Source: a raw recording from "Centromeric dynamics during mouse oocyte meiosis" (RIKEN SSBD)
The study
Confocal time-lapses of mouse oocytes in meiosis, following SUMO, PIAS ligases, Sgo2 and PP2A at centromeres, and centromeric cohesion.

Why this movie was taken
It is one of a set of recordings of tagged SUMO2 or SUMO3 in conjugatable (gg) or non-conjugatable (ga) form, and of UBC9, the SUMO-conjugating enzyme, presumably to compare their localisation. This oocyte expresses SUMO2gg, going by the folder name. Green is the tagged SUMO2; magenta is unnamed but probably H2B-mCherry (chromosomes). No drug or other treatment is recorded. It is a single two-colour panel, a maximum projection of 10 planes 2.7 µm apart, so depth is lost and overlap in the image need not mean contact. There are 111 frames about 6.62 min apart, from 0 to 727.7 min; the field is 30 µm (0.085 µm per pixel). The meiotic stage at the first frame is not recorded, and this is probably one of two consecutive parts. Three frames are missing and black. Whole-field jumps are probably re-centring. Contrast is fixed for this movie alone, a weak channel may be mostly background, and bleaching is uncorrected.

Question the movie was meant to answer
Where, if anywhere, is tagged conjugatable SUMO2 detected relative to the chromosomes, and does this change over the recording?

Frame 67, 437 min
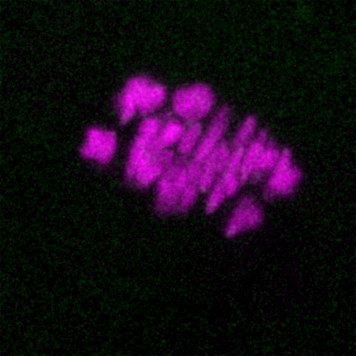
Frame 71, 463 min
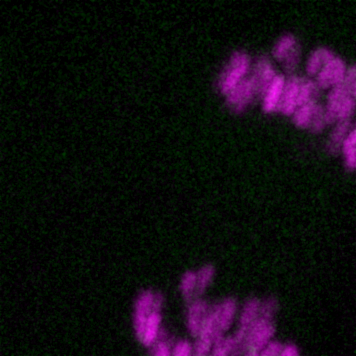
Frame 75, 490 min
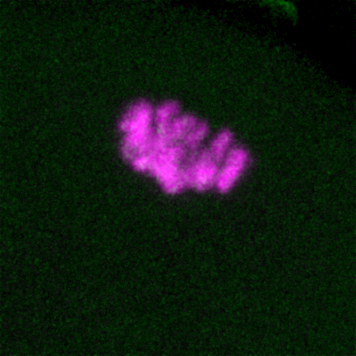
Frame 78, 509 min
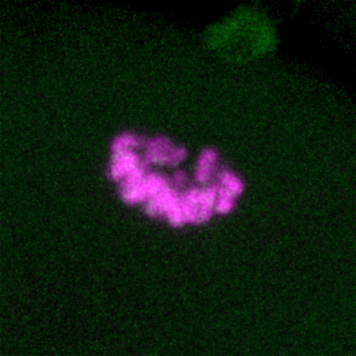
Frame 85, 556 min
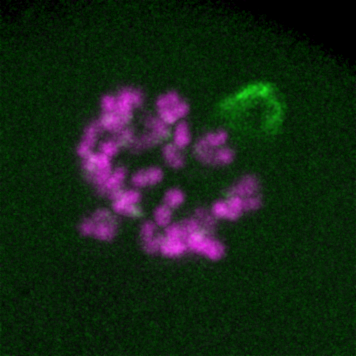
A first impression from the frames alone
SUMO2 builds up at the polar body midzone or midbody and becomes the brightest SUMO2 structure in the movie. Seen: no SUMO2 structure lies between the separated sets at 463 min. A beaded row across the separation axis appears at 476 min, a fibrous dome or disc by 496-509 min, a hollow ring or arc by 516-556 min, and a very bright lobed body by 576-582 min, far brighter than the chromosomal signal. Inference: SUMO2, or something it is attached to, is recruited to the central spindle after homologue separation and kept in the midbody remnant for at least about 100 min. The background asks only about chromosomes, so this is a separate site. According to my notes, a non-conjugatable oocyte also gave a weaker signal at its division bridge, so non-covalent binding or trapping may contribute.

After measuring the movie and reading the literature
SUMO2 ring where one polar body separates
In the one dividing mouse oocyte filmed here with conjugatable tagged SUMO2, the tag gathered at the site where the first polar body splits off, forming a hollow ring 6–7 µm wide that became the brightest SUMO2 signal in the film.

The tests that would settle this (a midbody marker, endogenous SUMO staining, a free-tag control, SUMO E1 inhibition, a second dividing conjugatable oocyte) cannot be run on these movies. What follows rests on one dividing SUMO2gg oocyte out of one.

In it, homologues are apart at 463 min. At 476 min a thin beaded row of SUMO2 lies across the axis between the two sets. By 509 min it is a dome at the oocyte's edge, and from 516 to 549 min a hollow ring 6-7 µm across. From 509 to 543 min its integrated excess grows about 15-fold, partly because it enters the field, while cytoplasm hardly changes; its smoothed peak goes from 3.3 to at least 12.9 times cytoplasm. It outshines the chromosomes. The observation is therefore right, but not a steady build-up: the object nearly vanishes at 562-569 min and a bright lobed body is back at 576-582 min. Tilting or leaving the imaged depth is the simplest cause; that it is one object is inferred. Projection can explain the dip and the overlap with the oocyte, but not the ring or its rise.

Place and order of shapes resemble the mouse meiotic midbody followed with MKLP1: midzone line, cap, ring, and signal kept beside the polar body. Midbody identity is likely but inferred.

Mechanism is open. Of three dividing non-conjugatable oocytes, SUMO3ga L11 has a clear V beside the polar body chromosomes, above random cytoplasm in 3 of 4 frames and up to 2.3 times cytoplasm. SUMO2ga L2 has a visible bar in its thin neck, but it exceeds random cytoplasm in only 1 of 9 frames, at most 1.7 times. SUMO3ga L5 shows none, with the site mostly out of view. So some enrichment needs no conjugation, at least for SUMO3. The far stronger gg ratio would fit added conjugates, but there is one oocyte per construct and the ga cytoplasm is much brighter, which lowers its ratio. An overexpression aggregate also remains possible.

SUMO at the midbody is already stated for cultured human cells, with KIF4A as a substrate, and SUMO governs central spindle proteins in worm oocytes. One mouse study saw endogenous SUMO-2/3 only on chromosomes at anaphase I, which counts against early midzone recruitment of the native protein. What may be new is the live course and ring shape at a mouse polar body site. The source article and two older mouse SUMO papers were not read, and Fig. S1C may show it. I score it a new case of a known kind.

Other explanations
1. Non-covalent binding or trapping in a dense midbody matrix as the main cause, about 35%. For: SUMO3ga V, 3 of 4 frames above null. Against: SUMO2ga is above null in only 1 of 9 frames, and neither ga reaches the gg ratio.
2. Overexpression aggregate collected at the abscission site, about 13%. For: very bright, one oocyte only, bright green cytoplasmic clumps at GV stage in the same session. Against: ordered row-dome-ring shape at the expected place and time.
3. Polar body nucleus, fragment or surface debris, about 7%. For: lobed at 582 min and overlapping the oocyte in projection. Against: begins as a thin row between the chromosome sets; no distinct magenta.
4. Autofluorescence or tag behaviour, about 5%: no untagged or free-tag control.
5. Projection, averaging or excerpting. Maximum projection could place a structure above or below the oocyte over it, and can flatten a tilted disc into an arc; it cannot make a ring or a 15-fold rise from uniform cytoplasm. It probably explains the dip at 556-569 min and the overlap with the oocyte. Smoothing and fixed contrast do not create the object; saturation hides its peak. Per-movie contrast does weaken gg/ga comparison. <2% as the whole explanation.

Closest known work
Nearest: PMC7390632 (opened) states that SUMO accumulates at the midbody in cytokinesis (citing earlier work) and that midbody kinesin KIF4A is SUMO2/3-modified. Same: SUMO at a midbody. Differs: human cultured cells. Left as possibly new: a live time course and hollow ring shape at a mouse polar body division site, in one oocyte.
PMC10654508 (opened; preprint PMC10602078): mouse oocyte midbody line, cap and ring with MKLP1. Same site and order; the word SUMO was not found in either text.
PMC11496499 (opened): endogenous SUMO-2/3 in mouse anaphase I only on chromosomes, not at the midzone. Goes against early midzone recruitment; it lists no telophase stage.
PMC6679583 (opened): SUMO controls central spindle proteins in C. elegans anaphase I oocytes. Other species; no midbody.
PMC9194678 (opened): SUMO around chromosomes in mouse oocytes; no midbody in passages read.
PMC5222697, PMC4616058: abstracts only.
Wang 2010 (not in the collection) and Yuan 2014: not read; may report SUMO at the midzone or midbody.

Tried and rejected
- Automatic brightest-spot search in ga movies picked noise or edges in many frames. Replaced by fixed positions with random-disc nulls, which weakened SUMO2ga: a check gave 1.4-1.7x at frames 58-59, but random cytoplasm discs reach 1.6-1.7x at the 95th percentile. SUMO3ga frame 97 also fails (1.55 vs 2.01).
- Mean-based gg ratios against peak-based ga ratios: not like for like; replaced by one metric.
- Raw brightness between movies: rejected, contrast is set per movie.
- Dimming at 556-569 min as true loss: judged less likely than leaving the z range, not excluded.
- L25 as a negative control: rejected, it never enters anaphase.

